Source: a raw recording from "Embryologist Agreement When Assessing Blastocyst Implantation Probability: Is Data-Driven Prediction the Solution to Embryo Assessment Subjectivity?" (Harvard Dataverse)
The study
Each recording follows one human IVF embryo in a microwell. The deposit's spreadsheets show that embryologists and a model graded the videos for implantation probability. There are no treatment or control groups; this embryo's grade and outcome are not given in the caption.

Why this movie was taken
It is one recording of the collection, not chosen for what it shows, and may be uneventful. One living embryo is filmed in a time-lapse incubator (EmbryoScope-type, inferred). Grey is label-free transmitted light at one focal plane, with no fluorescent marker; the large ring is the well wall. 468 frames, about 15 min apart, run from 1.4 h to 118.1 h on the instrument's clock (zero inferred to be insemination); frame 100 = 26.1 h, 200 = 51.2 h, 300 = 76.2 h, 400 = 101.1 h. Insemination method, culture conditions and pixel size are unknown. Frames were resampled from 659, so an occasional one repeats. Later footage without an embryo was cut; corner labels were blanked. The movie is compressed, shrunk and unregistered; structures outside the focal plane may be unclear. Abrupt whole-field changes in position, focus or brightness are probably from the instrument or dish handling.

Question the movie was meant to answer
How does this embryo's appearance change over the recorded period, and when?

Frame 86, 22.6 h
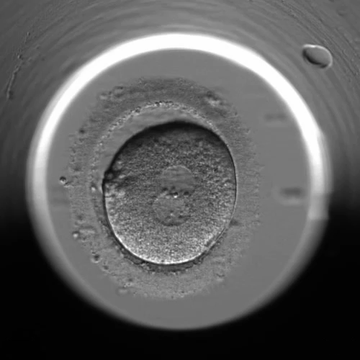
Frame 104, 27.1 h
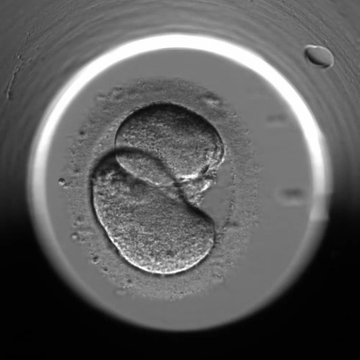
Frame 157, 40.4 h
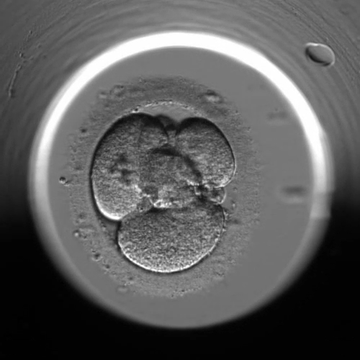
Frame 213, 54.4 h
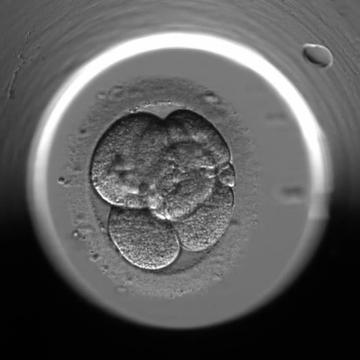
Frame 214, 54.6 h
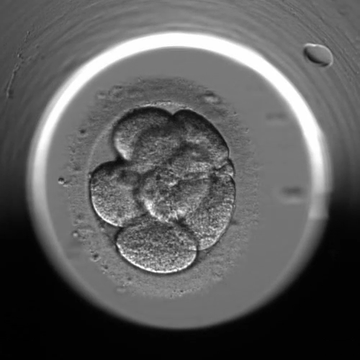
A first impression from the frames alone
A post-cleavage notch seems to recur in the next generation of the same lineage. Seen: a notch opens in one two-cell blastomere at 28.1 h, about 2 h after first cleavage, and travels along it without dividing it cleanly. At 41.4 h the central cell, which arose at 40.1-40.4 h, has a sharp wedge-shaped cleft running from its right edge toward its centre. The cleft is absent at 40.4 h and no longer a clean wedge at 44.6 h, when that region looks rough and subdivided. The notes do not describe this second event. The other two-cell blastomere and its daughters show nothing as deep. Inference: this lineage may inherit excess cortical contractility or a persistent furrow signal, giving pseudo-furrows soon after each mitosis. Alternatively, the second notch may be an abnormal early division or two cells overlapping.

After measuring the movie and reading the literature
Second "notch" is probably two overlapping cell edges
One cell of this two-cell human embryo is briefly creased by a travelling furrow, but the matching cleft reported in its daughter 13 hours later looks like the borders of two neighbouring cells seen through or across the central cell, so this movie does not show furrowing passed down a cell line.

The decisive test, other focal planes at frames 158-165, cannot be run: the movie has one plane. Within that limit, 1 of the 2 reported notches is a real crease, and the other is best read as overlap (1 event, 1 embryo).

After first cleavage at about 26 h the smaller blastomere becomes ragged at one pole. At 28.1 h a crease opens in its smooth outline. Concavity rises from 1.3-2.0 px (frames 104-107) to 5.6, 6.2, 4.5 and 3.8 px (108-111), and it travels about 34 px in 45 min (images). The sister's contour scores 1.8-4.6 px in the same period, so depth alone is not decisive; travel is what marks the crease. Drift is at most 0.4 px. The cell does not split in two. A small smooth body stays behind it until at least 40 h; whether it was pinched off cannot be told.

The lineage is right: the notched blastomere divides at frames 156-157 into an upper-right and a central cell.

The second figure has a bright upper side that is already present at frame 159, before any wedge, as the free lower margin of the upper-right cell. That edge drifts smoothly from y=182 to 172 through frames 159-165 and stays as a cell border. The lower side runs into the lower cell's outline at 159-161. When the central cell's rim crosses these margins, the picture looks like a cleft. Projection alone can therefore produce it.

Some measurements go against this. The upper edge dims to 83-99 where the rim crosses it. The lower edge is weaker at frames 162-163, and the rim is faint across the wedge mouth. So a small real infolding is not excluded, and I put overlap at about 85%.

Recurrence in a lineage was seen in 0 of 3 other movies, testable in 2. VSYF_113 showed one deep transient notch after first cleavage but was too fragmented to follow. Crossing outlines from overlapping cells were plain in 2 of 3, so this optical effect is common in the collection as sampled.

The dataset record does not mention the event, and its paper was not found in the open collection. The first crease fits published blastomere movement, with membrane waving or rolling and fragments (PMC6521525). Mouse cortical waves, at 80-150 s, cannot be identified at 15 min sampling (PMC8982894).

What is seen is one travelling crease and one set of crossing edges. Contractility, a persistent furrow signal and inheritance are untested. Nothing new remains to claim.

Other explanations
True infolding of the central cell, about 8%. For: right lineage, wedge look, faint rim at the mouth. Against: the upper edge is there before the wedge and is the neighbour's margin.
Abnormal early division of the central cell, about 3%. Against: no extra separate cell seen in frames 164-178; the 'subdivided' look fits the two neighbour borders.
Fragment or debris in the cleft, about 4%, may coexist. For: a fragment at the right edge before division and a dark body there from 164. Against: it does not make the bright upper edge.
Stage shift or repeated frames: excluded by drift <=0.4 px. Focus was not measured separately.
First notch as failed extra cytokinesis or reverse cleavage, about 10%: untestable without chromatin; it travels sideways and leaves no two comparable cells.

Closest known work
Nearest, PMC6521525 (opened, passages): 966 human embryos; movement after first cleavage classed as bouncing, wobbling (membrane waving/distortion) or twist-and-crumble (rolling followed by fragments), mean 3.84 h. Same: notch 1 fits it. Differs: passages read do not follow one blastomere to its daughters. Nothing is left as new here once the second figure is read as overlap.
PMC8836137 (opened, passages): fragments form from first division and may be reabsorbed. Same: fragments. Differs: no lineage recurrence in passages read.
PMC8982894 (opened, passages): mouse cortical waves, period 150 to 80 s from zygote to 8-cell. Same: travelling contraction. Differs: far faster than this 45 min crease, not resolvable at 15 min.
PMC9356443 (opened, passages): recurrences of reverse cleavage, human. Differs: fusion or failed cytokinesis.
PMC11151110 (abstract only): larger two-cell blastomere divides first. Same here.

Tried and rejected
Texture mask of the embryo followed the zona. Ellipse fit to the upper-right cell degenerate; residuals (24-29 px) not used. First concavity measure caught stray zona points, replaced in a check. Texture inside the wedge (30) versus cytoplasm (20) and perivitelline space (7.4): formally against an empty gap, but the box includes edges, so not used. Sister contour measured as control: it overlaps the notch depths. My first-draft statement that the rim clearly passes outside the wedge mouth was too strong and is withdrawn.

